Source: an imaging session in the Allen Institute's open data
# Noradrenaline axons and a rewarded neuron burst together when the mouse moves

A thirsty mouse was given water for activating one neuron in its motor cortex. Running through the same half millimetre of tissue were labelled axons from the locus coeruleus, the brainstem source of cortical noradrenaline. These axons are a candidate for the signal that tells cortex which activity paid off.

They did burst when water came. But they also burst for licks that brought no water, at the start of trials, and most times the animal stirred. The rewarded neuron shared their link to movement, though not their response to licking. Of 237 neurons, it was the second most closely tied to movement and the third most closely tied to the axons. When the task was made harder, the neuron did not become more active while activity could earn water. Its only clear gain came after the water had arrived.

All measurements below come from one 20-minute session in one mouse.

## The circuit and the task

The cells lay about 200 µm deep in primary motor cortex, in layer 2/3, of a female mouse nearly six months old. Cortical neurons carried a red calcium indicator, jRGECO1a. Noradrenergic neurons had received a green indicator targeted to axons, jGCaMP8s. Both colours were imaged 19 times a second. Activity is given as a percentage change in fluorescence, which follows firing but does not measure transmitter release. The axon percentages are diluted by light from surrounding tissue, so they are best compared with one another.

Each trial began with a water spout withdrawing and a tone sounding. Whenever one chosen cell, the conditioned neuron, brightened past a fixed threshold, a motor brought the spout closer. If the spout arrived within 10 seconds, the next lick released water. The next trial then waited until the neuron had fallen quiet. The mouse succeeded on 80 of 108 trials. Its earlier experience with the task is not documented.

No video was available, so small jolts of the brain under the microscope stand in for body movement. They show when the mouse moved, but not which part of it moved, and they cannot separate movement from the arousal that goes with it.

## The axons carry one shared, fast signal

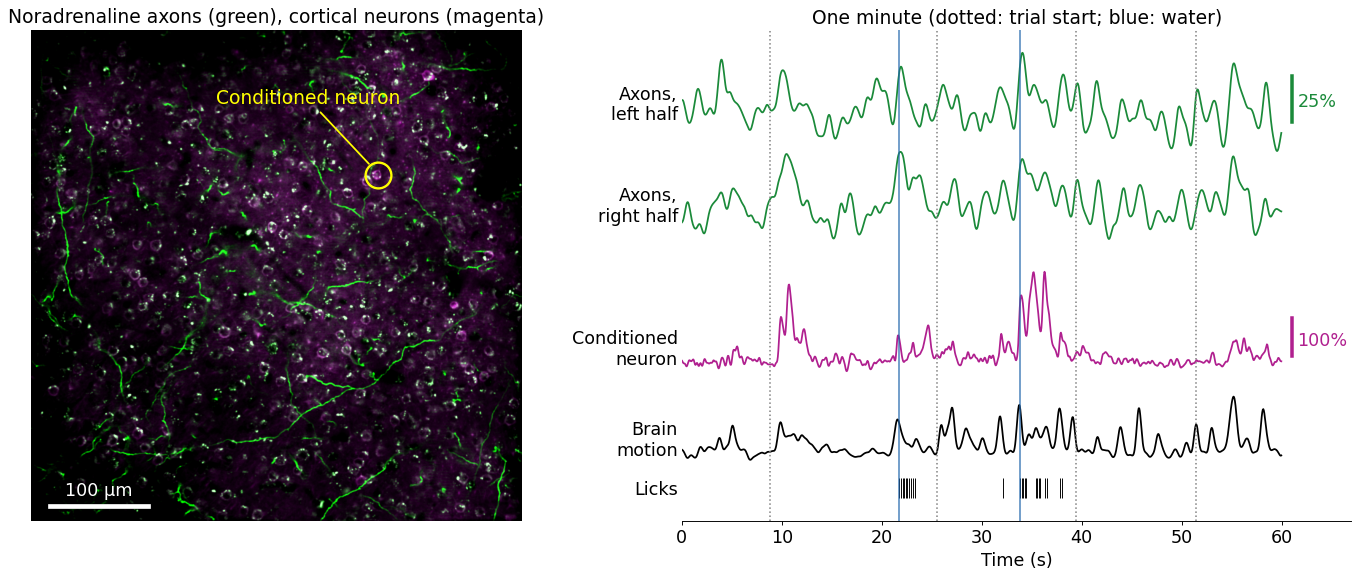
Thin green fibres cross the field, some for hundreds of micrometres. Single stretches were too dim to follow burst by burst, but together they gave a clear signal. Axons in the left and right halves of the field rose and fell together, with a correlation of 0.67. Two random halves of the same axons agreed about as well, so position made little difference at this scale. Of 62 separate stretches, 46 measurably followed the rest.

The shared fluctuations were brief, a little under a second wide. They tracked brain motion with a correlation of 0.59 and lagged it by about 0.2 seconds.

Motion can fake such a signal by carrying thin fibres in and out of focus. The field holds a natural control: green specks, probably pigment granules, that lie away from the axons. The specks did not brighten with motion, and if anything dimmed slightly. They did brighten by about 3% during licking, so roughly a quarter of the axons' lick response could be optical.

The shared signal agrees with other work. Noradrenergic axons millimetres apart share a signal that follows arousal and whisker movement (Collins and colleagues, eLife, 2023). The likely cause is common input to locus coeruleus neurons, although some of the stretches here may be branches of one cell. For this task, it means that the conditioned neuron probably receives the same noradrenaline message as its neighbours.

## The conditioned neuron belongs to a scattered movement ensemble

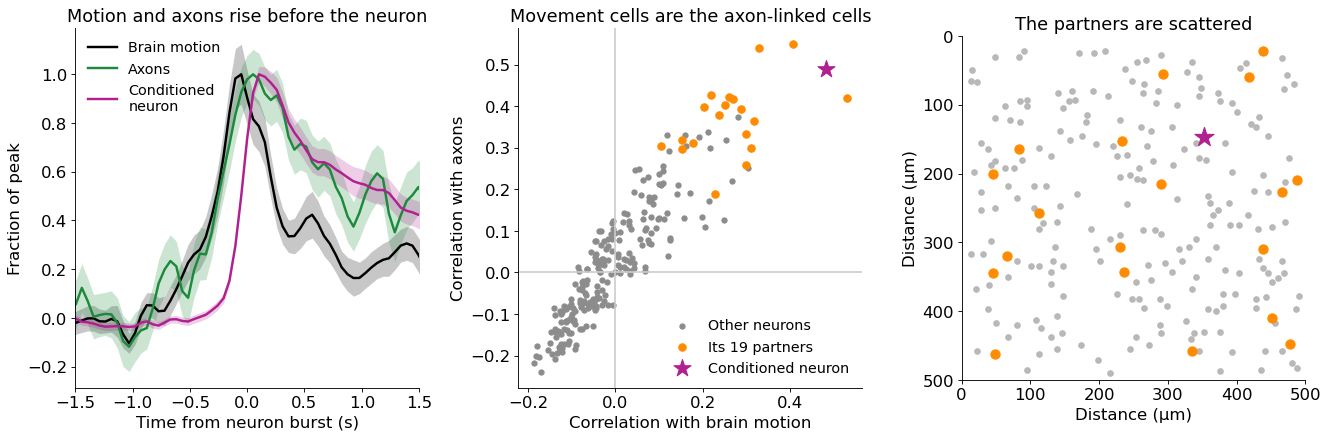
The conditioned neuron produced 104 distinct bursts out of a quiet background. Brain motion and the axons began rising together, and reached half their peak about 0.2 seconds before the neuron did. Timing everything from the neuron's own bursts exaggerates that gap. Around jolts of the brain, and over the whole recording, the axons' lead was about 0.1 seconds. The slower red indicator could account for all of it, so the lead does not show that the axons fire first or drive the cell.

The axons rose by 10% around these bursts, while the green specks stayed flat. Licks and tones were not needed. For the 36 bursts more than a second from either, the axons rose by 13%. Nor were the axons simply reacting to the spout moving, since they were already rising when the neuron set it in motion.

The neuron's correlation with the axons was 0.49, against 0.02 for the median cell. Sliding the two records out of register never gave more than 0.13. The link survived removal of the surrounding tissue's glow, and held for axons over 150 µm away (0.46). The neuron's high rank owes something to its being one of the clearest cells in the field.

Most of the link was shared behaviour. With motion, licking and trial events accounted for, the correlation fell to about 0.2. The same pattern ran through the population: the more a neuron followed motion, the more it followed the axons (correlation across cells, 0.91), as is partly expected when the two signals are so alike. In all, 96 neurons rose with the axons and 80 fell. The falls were weak. Forty-one cells had correlations above 0.2, and only five below −0.2.

Nineteen neurons were close partners of the conditioned neuron, with correlations above 0.3. They were not its neighbours. The nearest was 92 µm away, and their median distance was 228 µm, against 222 µm for all cells. The partners also followed the axons, with a median correlation of 0.38. On held-out stretches of the session, the best single neuron predicted 27% of the variance in the axon signal, and the best 20 predicted 47%.

The probable mechanism is a common drive that accompanies movement and reaches both the locus coeruleus and a scattered subset of motor cortex. The mouse may therefore have worked the spout by moving its body, with the neuron reporting that movement. The link to the axons was already present in the first 15 trials (0.42) and changed little later (about 0.5), so it probably predates the session.

## The axons mark the lick more than the water

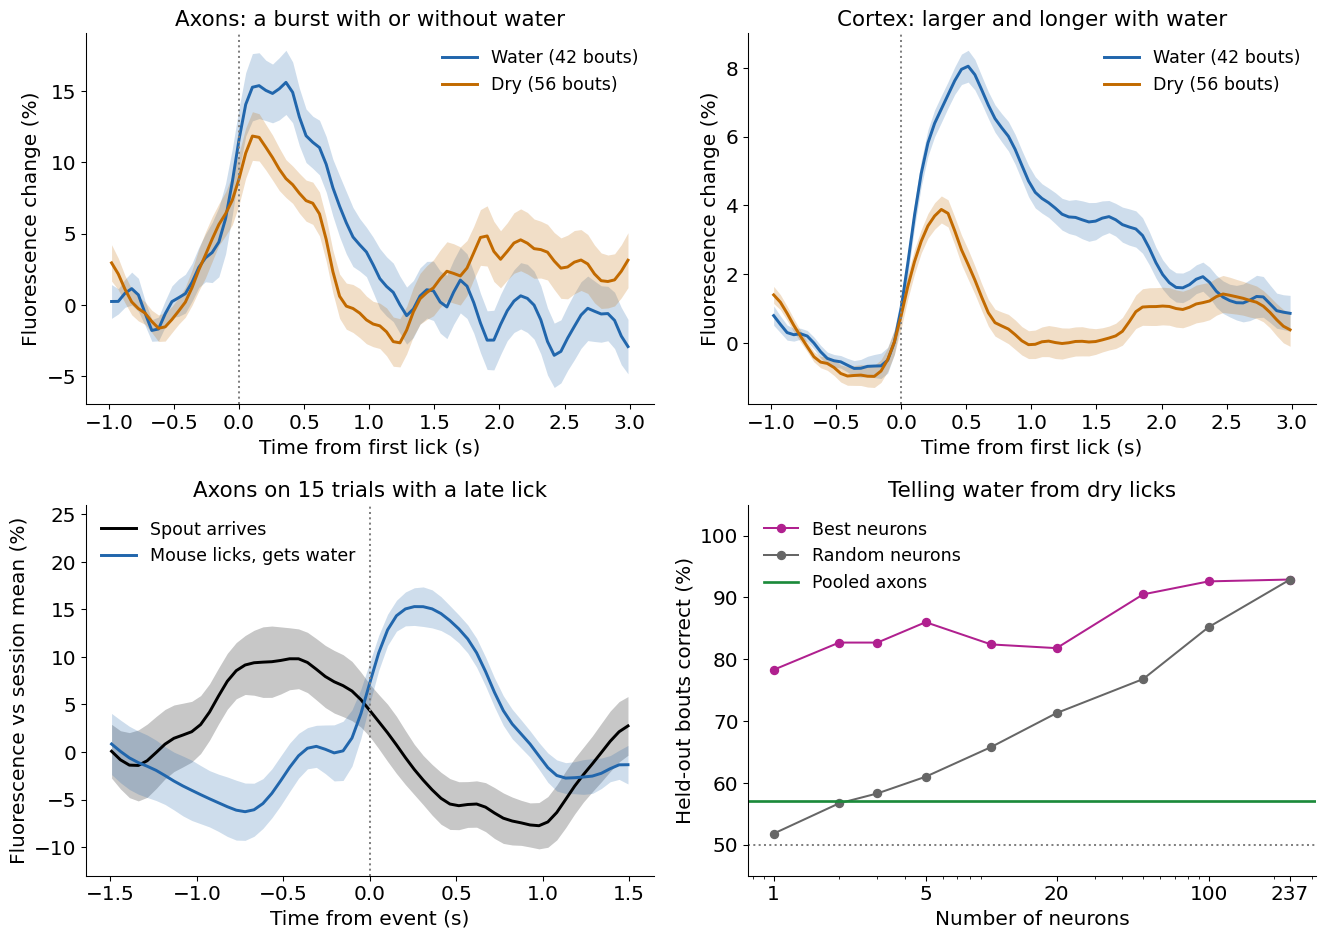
When the mouse started a bout of licking and received water, the axons brightened by 14% over the first 0.6 seconds. The rise began before the tongue touched the spout and was about two-thirds complete at contact, so water cannot have started it. The burst lasted about 0.8 seconds and ended while the mouse was still drinking.

The mouse also made 56 dry bouts, licking either before the spout was fully in place or after the reward had been taken. These raised the axons by 9%, two-thirds of the response in the 42 rewarded bouts that began from a pause. The extra response with water was marginal (p = 0.04) and depended on the baseline chosen. Rewarded bouts also held twice as many licks in that interval, shook the brain more and brightened the specks more.

Fifteen trials separated success from its collection, because the mouse waited more than a second before licking. The axons stood 9% above their average as the neuron brought the spout in. They dropped to 5% below average after it arrived, as the mouse became still, then rose to 14% above when it finally licked. The drop and the second rise occurred on nearly every trial. Reaching the goal evoked no burst of its own, though no sound announced it and the mouse may not have noticed.

Here the conditioned neuron parted from the axons. It showed no reliable rise at these delayed licks, or at the dry bouts. The axons thus seem to answer a wider range of actions than the neuron does.

In other tasks, locus coeruleus axons report mismatches between movement and vision (eLife, 2023, PMC10328511), and cortex-projecting locus coeruleus neurons signal errors in reward prediction (Nature, 2026, PMC13754599). The evidence for such a signal here is thin. In its favour, axon activity at reward grew from 9% to 14% above average as rewards became rarer (p = 0.03). But bursts at dry licks tended to grow too, and the two trends could not be told apart. The reward burst also tended to be larger after a missed trial or a long wait, but neither link was reliable once time in the session was allowed for. Running out of time caused no reliable change, though nothing signalled that moment to the mouse. A large burst did not predict more activity in the conditioned neuron on the next trial (correlation 0.08).

The simplest reading is that the locus coeruleus is recruited as an action begins, with at most a modest addition for the outcome.

## Cortex separates drinking from dry licking

The cortical neurons drew a sharper distinction. In the second after water, 82 of the 237 cells (35%) became more active. Between about 10 and 40 became less active, depending on how background light is treated. The average neuron brightened by 6.0% at the start of a rewarded bout and by 2.7% for a dry one. With water the response lasted about two seconds; without it, the response was over within one. Thirty-four neurons responded more with water, and only a handful responded more without.

The population began to distinguish the two kinds of bout 0.1 to 0.2 seconds after first contact. The best single neuron classified 78% of held-out bouts correctly, where chance is 50%. The best five reached 86%, and all cells together 93%. It took about 100 randomly chosen neurons to match the best five, so a few cells carried the distinction far better than the rest. The pooled axons managed 57%, close to chance, though their signal is also noisy.

Three cells, picked as extremes, show the range. A large neuron with several visible dendrites brightened by 81% around a second after water, and by 2% after dry licks. The neuron most tightly linked to the axons behaved much as they did, giving a half-second burst at either kind of bout (51% with water, 37% without). A third preferred dry licks, with 20% for these and 5% for water.

This need not be a code for reward. Counting licks alone classified 96% of bouts, as well as the whole population did. The water-preferring cells probably follow sustained tongue and jaw movement, or the feel of liquid in the mouth. Cortex here seems to describe how an action unfolds, while the axons mainly mark its beginning.

## Trial start reaches the axons but few cortical cells

The start of a trial raised the axons by 7%, with a peak about a quarter of a second after the tone. The green specks changed by 1%. Brain motion also rose briefly, by about a quarter, so part of the burst may go with a flinch. Movement is probably not the whole cause, because the axons still responded on trials that followed a miss, when the brain moved little.

The average cortical neuron did not respond. No more than eight cells rose reliably, and at least as many fell. The conditioned neuron was among those that rose, mainly in the first half of the session.

The clearest response came from its immediate neighbour, 15 µm away. Relative to its usual fluctuations, this cell responded four times as strongly as any other. It began about 0.1 seconds after the spout started to withdraw, no later than the tone itself, so it probably sensed the spout's departure. Its response shrank from 62% in the first 15 trials to 17% in the second half of the session, perhaps through habituation to a repeated event. Although the two cell bodies almost touch, their activity was nearly unrelated (correlation 0.09).

The axons answered trial start about as well on missed trials as on successful ones (6% and 7%). The difference came afterwards. In the hardest part of the session, over the next few seconds, misses had less brain motion than slow successes (p = 0.01) and lower axon activity (p = 0.03). On failed trials, then, the start signal still reached the locus coeruleus, but the mouse stayed comparatively still and the conditioned neuron stayed quiet. A brief burst in these axons was not enough to set the neuron going.

## The neuron's activity grew where it earned nothing

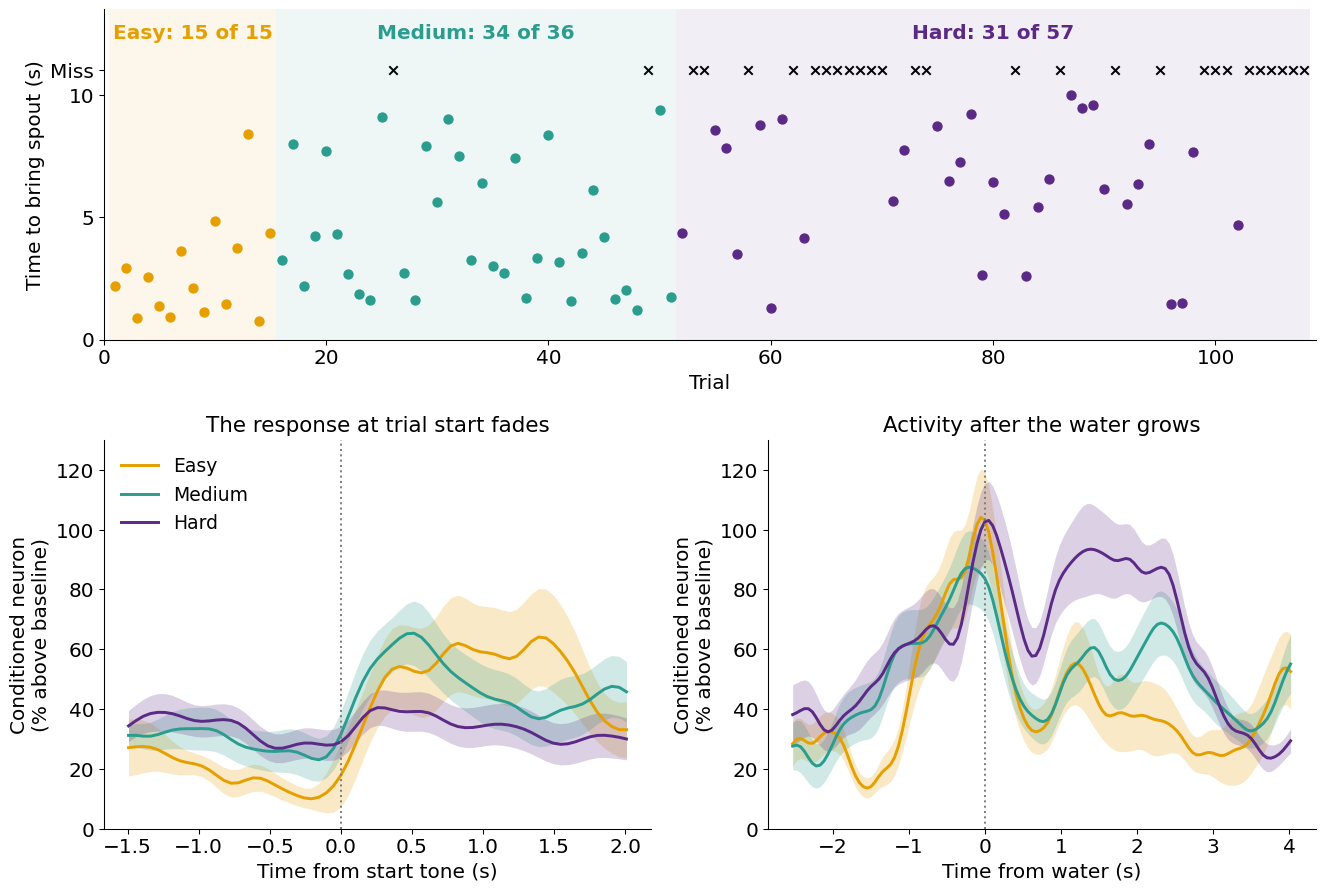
The task was made harder twice. From about trial 16, the same fluorescence gave 49% of the original command to the motor, and from about trial 52 it gave 37%. Success fell from 15 of 15 trials to 34 of 36, and then to 31 of 57. The median successful approach lengthened from 2.2 to 3.3 to 6.4 seconds. The last six trials were all misses, by which time the mouse may also have been less thirsty.

Some of this decline was optical. The neuron's resting fluorescence faded by 13% while the threshold stayed fixed. That fading alone removed about a third of its above-threshold signal in the hard stage.

Even with fading allowed for, the neuron did not compensate. During the period when it could move the spout, it averaged 34%, 31% and 22% above baseline in the three stages. The fall came from the misses; on successful trials it held at about 35%. Its activity in the last second before water was steady, at 80%, 75% and 73%. Its rise at trial start shrank from 36% to 6%, partly because it was already more active beforehand. Averaged over all moments, it was about as active during the task as in two minutes of rest recorded earlier.

One period did gain. The neuron dipped as drinking began and then rebounded. Between one and two seconds after water, its activity doubled across the stages, from 45% to 54% to 91% (trend over trials, p = 0.002). Late activity holds up the next trial, and the median wait after water grew from 3.6 to 4.5 seconds. The axons showed no matching growth.

Hard trials tend to be won when the neuron is already in an active spell, and that selection alone would produce about a quarter of the rise. The mouse also licked less as the session went on. Yet the trend remained after allowing for activity before the reward, licking and brain motion (p = 0.006). Still, four other neurons showed a steadier increase in that interval and five a steadier decrease. The effect was noticed in the data and not predicted, so it needs repeating.

In a larger study of this task, conditioned neurons on average doubled their activity within 40 trials, with increases both before and after reward (bioRxiv preprint, 2026, PMC12991118). Those cells were chosen for responding weakly at trial start, whereas this one responded from the outset and won every early trial. It showed only the later increase. One guess is that the mouse resumed a rewarded movement, or simply fidgeted, as soon as the first licks were over. But neither brain motion nor the average activity of the neuron's 19 partners grew in that interval, so the cause remains unknown.

## What this suggests about the circuit

In this patch of motor cortex, noradrenergic axons carry a brief, shared signal when the animal starts to act or a trial begins. A scattered group of neurons is active at many of the same moments, and the cell chosen to control the spout was one of them. A larger group responds during drinking and carries much more detail about it. The two groups overlap: 12 of the conditioned neuron's 19 partners also rose after water.

This neuron's bursts therefore tended to coincide with raised axon activity whether or not water came. If noradrenaline helps to strengthen active synapses, it would favour the whole movement ensemble, and some other signal would have to say which attempts succeeded. That is a hypothesis. The axons were not manipulated here, a pooled signal could hide a minority of reward-selective axons, and the neuron showed no useful learning. The axons might behave differently in a session where the conditioned neuron is unrelated to movement and the mouse does learn to drive it.

